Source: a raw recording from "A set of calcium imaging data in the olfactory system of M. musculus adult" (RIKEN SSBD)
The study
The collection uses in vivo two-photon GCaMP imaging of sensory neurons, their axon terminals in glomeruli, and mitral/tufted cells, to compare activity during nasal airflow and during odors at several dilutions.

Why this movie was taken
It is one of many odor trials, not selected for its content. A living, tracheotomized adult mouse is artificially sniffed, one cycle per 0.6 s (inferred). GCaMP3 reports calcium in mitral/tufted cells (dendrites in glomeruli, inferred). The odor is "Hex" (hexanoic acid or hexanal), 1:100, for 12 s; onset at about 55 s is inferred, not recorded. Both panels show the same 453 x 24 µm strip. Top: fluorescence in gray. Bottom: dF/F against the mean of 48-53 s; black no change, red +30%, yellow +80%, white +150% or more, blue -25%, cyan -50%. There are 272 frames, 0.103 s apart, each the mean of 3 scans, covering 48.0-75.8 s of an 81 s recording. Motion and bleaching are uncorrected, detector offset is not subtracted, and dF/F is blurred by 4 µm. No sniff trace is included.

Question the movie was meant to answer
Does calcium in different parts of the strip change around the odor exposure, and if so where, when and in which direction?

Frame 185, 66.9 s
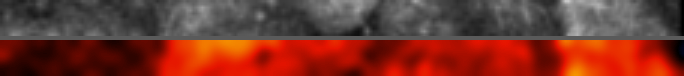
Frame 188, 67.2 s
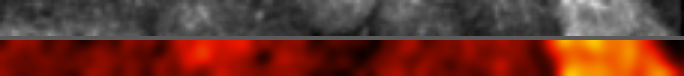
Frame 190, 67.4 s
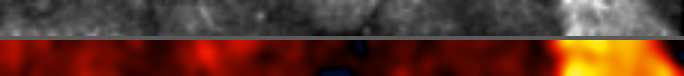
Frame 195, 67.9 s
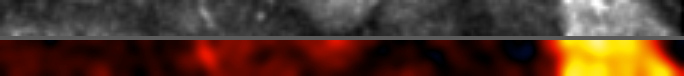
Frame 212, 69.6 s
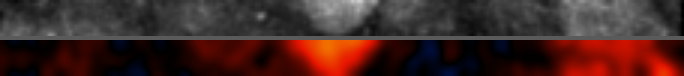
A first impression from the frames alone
Tufts of one glomerulus become more excited as the odor apparently ends. Seen: from 67.0 s GCaMP3 signal in this glomerulus climbs from about 52% to about 90% at 68.1 s, while the broad territory, the tapered glomerulus and the cleft's far neighbour fall toward baseline. The troughs between sniffs almost fill in, and the glomerulus keeps a sharp inner border. Known: indicator decay alone cannot produce a rise. Inference: the receptor input may escape concentration-dependent adaptation, block or antagonism as the dose falls, or the tufts may be released from inhibition. The near-loss of troughs hints at a sustained drive that differs from the inhalation-paced drive seen during odor. Earlier notes say it recurs in three other trials of this field.

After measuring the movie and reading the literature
One glomerulus brightens when the odor apparently stops
When a 12-second odor apparently ends, one ball of nerve endings in a mouse's smell centre, already excited by the odor and then faded, brightens again for about a second and a half while five other measured regions fall or stay flat, in all four recordings of this one field.

The tests that would identify a cause cannot be run here: there is no odor or valve trace, blank switch, dose series, axon imaging or drug. What follows is one glomerulus, in 4 of 4 trials of one field.

When the odor apparently stops, most measured regions of this strip go quiet within about a second. The large right-hand glomerulus does not. In the main movie it responds strongly at onset (dF/F 1.25), fades to sniff peaks near 0.5, then climbs to 0.83 and 0.91 on the next two cycles and decays over about 3 s. Post-odor maxima in the four trials are 0.90-0.93. Two-cycle means rise by 0.23-0.30 in all four; in trials 1-3, where the control could be read, pseudo-offsets during odor gave -0.20 to +0.01.

An optical artefact is unlikely: texture, position and border hold. Decay cannot raise a signal, and corrected drive rises for any plausible decay time. Averaging three scans blurs timing but cannot produce opposite changes in neighbouring regions.

Several measurements limit the claim. The onset response was larger in 4 of 4, so this is partial recovery. Trial 1 barely exceeds its late-odor peaks. Gaps between sniffs fill for about two cycles only, and sniff modulation continues at 54-76% of its former size, so the drive is not simply sustained. The tapered glomerulus dips and then becomes active again, and the far-left region hardly changes. The rise is later in trial 3, where onset is 0.2-0.3 s later, but one shifted trial on a 0.6 s sniff grid is weak evidence of stimulus locking.

Cause is inference. Falling dose may unmask this glomerulus: input persists while inhibition or input block fades. Non-monotonic dose curves are common in mitral/tufted glomeruli (PMC11908152). Neighbours mostly fall 0.1-0.2 s before the rise is detected, as release from inhibition predicts, but shared odor input predicts this too, and two readings disagree. A sensory-neuron origin is as open (PMC8059884). A general valve surge is unlikely, since four odor-driven regions fall in 4 of 4, but a stimulus specific to one receptor is not excluded.

Offset excitation is known in mouse mitral/tufted glomeruli (PMC13066794), the nearest paper opened, and in juxtaglomerular cells (PMC3578271). In the former, ON and OFF patterns oppose each other; here one glomerulus does both, and only that combination is left as new. Sniff bursts, which mimic offset responses (PMC3610170), are unlikely because the cycle stays at 0.60-0.61 s. The source paper could not be opened and may plot these traces. I class this as a new case of a known kind.

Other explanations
(1) Presynaptic unmasking: this receptor's neurons recover from block, adaptation or self-antagonism. For: one glomerulus, sniff-modulated tail; mitral/tufted calcium usually follows glutamate input (PMC8059884). Against: nothing measured; untested. 30% (within the 65%). (2) Bulbar release from inhibition. For: neighbours mostly fall 0.1-0.2 s before the rise is detected. Against: two discordant readings, 0.1 s sampling, and a common odor cause gives the same order. 35% (within the 65%). (3) Valve-closure surge, pressure change or contaminant. For: no odor trace; not refuted. Against: a general surge should raise other odor-responsive regions, and the broad, tapered, far and mid regions fall in 4 of 4. A stimulus seen by one receptor only is not excluded. 18%. (4) A bulb- or cortex-made OFF response needing no residual odor. For: published OFF responses in mouse mitral/tufted glomeruli. Against: published ON and OFF patterns oppose each other, whereas this glomerulus does both; sniff-modulated tail (weak, since clean airflow also modulates it before odor). 14%. (5) Motion, focus, decay, display or averaging. Against: checks. 2%. (6) Sniff change, a known cause of apparent offset responses in awake mice (PMC3610170). Against: period 0.60 to 0.61 s at most; amplitude of airflow was not recorded. 1%.

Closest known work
Nearest: PMC13066794 (opened, passages): mouse mitral/tufted glomeruli show OFF responses, with ON and OFF population patterns anticorrelated. Same: cell type, glomerular dendrites, offset excitation. Differs: GCaMP6f, 5 s odors, no artificial sniffing in the passages read; those passages do not describe one glomerulus with strong ON, fade and re-rise. What is left as new is only that combination. PMC11908152 (opened, passages): non-monotonic mitral/tufted dose curves, modelled by inhibition; fixed doses, not a falling dose. PMC3578271 (opened, passages): OFF juxtaglomerular neurons that follow odor duration; different cells. PMC6397952 (opened, passages): dose-change spikes, 46/49 with the opposite sign to this. PMC8059884 (opened, passages): postsynaptic calcium mostly follows glutamate. PMC3610170 (opened, passages): offset responses from sniff bursts. PMC4672005 (opened): its passages concern sniff timing only. PMC8474650, PMC7335155 (opened with offset terms): no match. PMC3098702 could not be opened.

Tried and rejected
Indicator decay alone: rejected across assumed decay times 0.3-1.2 s. Chance fluctuation within the odor: rejected by pseudo-offsets in trials 1-3. Motion, focus, border drift, duplicate frames: not found; a bead elsewhere shifts up to 0.7 panel pixel from pre-odor to post-odor, but the right glomerulus shifts at most 0.1 from odor to post. Averaging and excerpting: each frame averages 3 scans (0.1 s) and dF/F is blurred by 4 um, neither of which can create a rise lasting 1.5 s across a glomerulus roughly 60 um wide with opposite change next door; averaging does limit timing. A single strip cannot rule out tissue outside it, and the 48-53 s baseline without offset subtraction scales amplitudes but not direction. Gray-panel dF/F was inflated by an unknown black level and not used for numbers. 'Sustained instead of inhalation-paced' drive: only partly right. 'More excited' in the absolute sense: rejected. Timing as a test of disinhibition: inconclusive. The fixed 11.59 s onset-to-last-peak interval is set by the sniff grid and frame time, so it supports stimulus locking only weakly. Phase change between tapered and right glomeruli: seen, origin ambiguous, not claimed.

